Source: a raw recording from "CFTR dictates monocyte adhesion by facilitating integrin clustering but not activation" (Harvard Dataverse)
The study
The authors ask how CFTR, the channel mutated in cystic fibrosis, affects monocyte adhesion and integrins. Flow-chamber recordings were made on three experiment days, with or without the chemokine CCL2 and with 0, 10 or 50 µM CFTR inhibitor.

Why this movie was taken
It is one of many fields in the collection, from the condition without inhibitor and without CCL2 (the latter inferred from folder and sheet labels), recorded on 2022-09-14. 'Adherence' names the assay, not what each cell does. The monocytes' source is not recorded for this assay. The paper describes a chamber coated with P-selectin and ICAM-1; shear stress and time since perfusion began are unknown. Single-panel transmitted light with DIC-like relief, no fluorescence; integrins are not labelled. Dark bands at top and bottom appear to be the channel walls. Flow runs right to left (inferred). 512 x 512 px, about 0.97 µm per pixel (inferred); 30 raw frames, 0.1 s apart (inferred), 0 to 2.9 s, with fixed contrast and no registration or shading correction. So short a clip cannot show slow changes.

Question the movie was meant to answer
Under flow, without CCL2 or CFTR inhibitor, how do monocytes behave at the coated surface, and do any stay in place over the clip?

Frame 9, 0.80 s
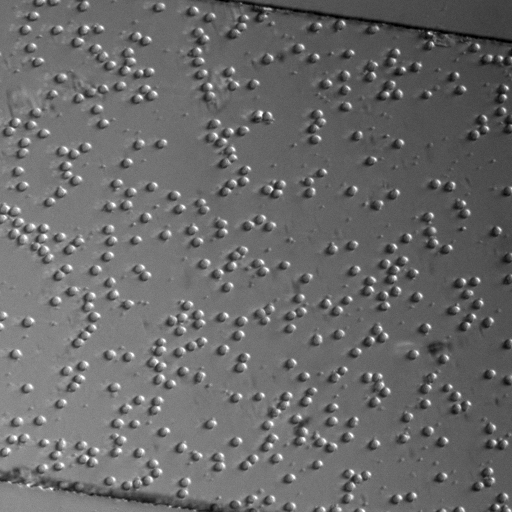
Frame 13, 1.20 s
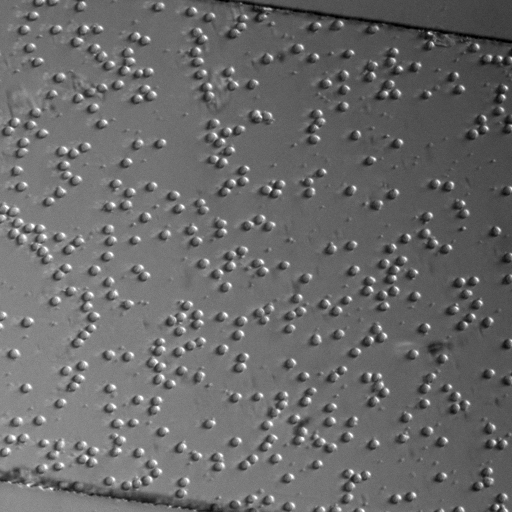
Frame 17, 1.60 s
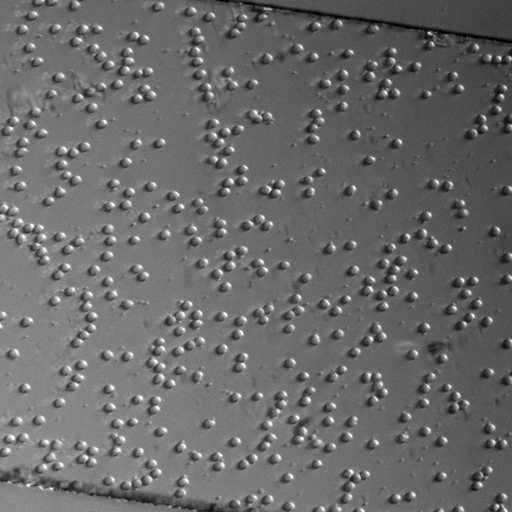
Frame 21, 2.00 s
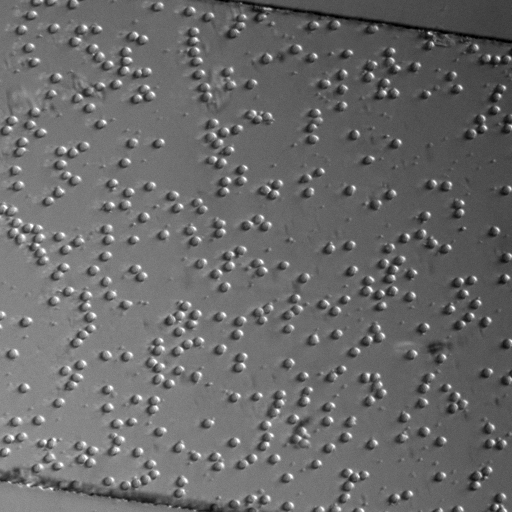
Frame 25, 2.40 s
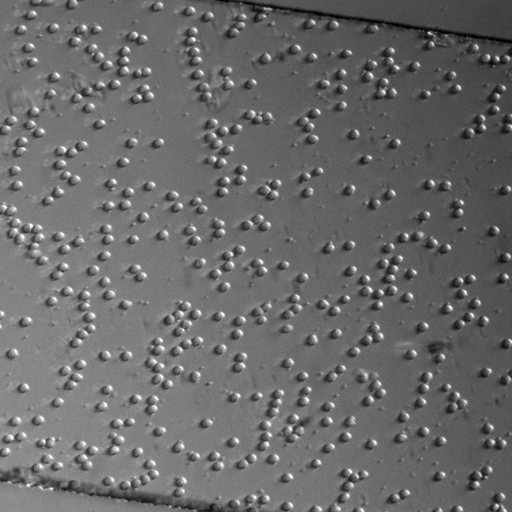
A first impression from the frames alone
Released monocytes pass a slow neighbour and stop on its downstream side. Seen in frames: at least five slips end with the runner just downstream of the cell or cells it passed, usually still touching, after about 15 to 20 µm. Known: leukocytes can bind each other through L-selectin-PSGL-1, and the flow is slower in the lee of an attached cell. Inference: the runner may pivot about a cell-cell bond or a lingering tether, settle in sheltered flow, or stop at random in a crowded field. If non-random, this leapfrogging would move cells through clusters without losing them to the stream, a rearrangement mode the simple picture of roll, slip and recapture does not include.

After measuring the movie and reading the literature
Slipping monocytes hop past a neighbour and stop
In two crowded fields of slowly moving monocytes, 15 of 21 sudden forward slips ended against the sheltered side of a cell just passed, but crowding and the short slip length may explain most of this, and the cause was not tested.

First, what is missing or came out against the idea. No bond, tether or flow was measured, and the blockade and bead tests cannot be run on these movies. The fairest null, real start sites with shuffled slip vectors, is beaten in four of eight settings (P=0.008-0.018) and not in the other four (P=0.10-0.31). The census was by eye and unblinded.

What is seen. Most cells in this field creep downstream at about 0.2 px per frame, and about half touch another cell. A few slip abruptly. All five places named by the first reader contain a hop of 12-21 px ending 7-12 px, centre to centre, from a cell it passed. Four are clear; in the fifth, at frames 25-26, a pair sliding together is not excluded.

Across the two dense fields without CCL2, 15 of 21 slips of at least 8 px ended lee-side in contact (7 of 11 here, 8 of 10 in field 4), and 18 of 21 began in contact. Six did not end lee-side. Without the five hops that prompted the idea, it is 10 of 16. One doublet in a CCL2 field did the same. Three sparse fields did not show it; one had an isolated cell that slipped and stopped alone, and another an incoming cell that paused in front of a rolling cell and left. Those fields have too few contacts to serve as controls. The claim covers the 21 slips in two fields, not monocytes in general.

Could the data handling create it? Frames are raw, without projection, averaging or registration. Drift along the flow is poorly constrained, so the creep speed is uncertain, but drift cannot move one cell 8 px past its neighbour. At 0.1 s spacing, a path within one frame is inferred, and a 3 s excerpt cannot show how long the contact lasts; in three field 4 events the gap had widened to 13-14 px.

Reading. Slips thrown at random into the map end lee-side 15-28% of the time, so stopping places are not random in that sense. But runners start beside or behind a neighbour and move one to two diameters, which forces much of the result. I prefer release and surface recapture shaped by that geometry, at about 50%; a cell-cell bond, a tether or shelter may add to it. All of these are inferred.

Nearest opened paper: microjumps after tether breakage on P-selectin (PMC4928115). What is left as new is only the stopping place beside a touching neighbour. The source paper could not be opened.

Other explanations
Shares are for the main cause and sum with the best explanation to about 100%.
(a) Cell-cell bond (L-selectin/PSGL-1) or lingering tether pivots the runner, about 20%. For: contact usually remains; excess over the matched null at 11-12 px. Against: no excess at 13.5-15 px; gap widens to 13-14 px in three events; no tether seen, no blockade.
(b) Sheltered flow lets the runner rebind, about 15%. For: a field 1 incoming cell paused lee-side for 2-3 frames. Against: it then left; flow not measured, no inert beads.
(c) Stopping at random, unrelated to the start, about 12%. Against: 15 of 21 against 15-28% in the map-wide nulls. For: 10 of 16 once the five prompting hops are removed (no null rerun for this subset); selection by eye may favour contacts, since clusters are where tracks break.
(d) Drift, splice, compression or tracking artefact, about 3%. Frame differences are even and neighbours do not jump with the runner.

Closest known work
Nearest opened: PMC4928115 (passages), neutrophils on P-selectin make forward microjumps when tethers break. Same: abrupt forward jump of a rolling cell. Differs: neutrophils, 10 dyn/cm2, single cells; no neighbour effect in the passages read. Left as new: only the stopping place relative to a touching neighbour, in 15 of 21 slips.
PMC8230032 (passages): review of neutrophil tethers about 20 um long; it lists Kunkel 1998 on primary and secondary capture, seen only as a reference title. Secondary capture of free cells by adherent leukocytes is established knowledge, not read here. Differs: here the runner is already on the surface and usually touching.
PMC13685610 (passages): related study of monocyte adhesion; no neighbour hopping in the passages read.
PMC4474963, PMC8113856: not opened; search hits only.

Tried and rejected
Not run: blinded census, a matched null for field 4 alone or without the five prompting hops, detector-only slip rates for touching and lone cells, 60 s recordings. Not possible with these data: selectin blockade, inert beads, flow measurement.
Automatic linking alone was rejected, as it mislinked halos and debris. The first template was off-centre by about 5 px and was rebuilt. Slips under 8 px, and a few ambiguous or edge events in field 4, were left out. A uniform-length null (25-50% expected) was judged too lenient. Checks failed on code errors. No inhibitor or CCL2 effect was tested: density differs too much. Other searches (25-27, 32, 33, 36, 37) gave no direct report.

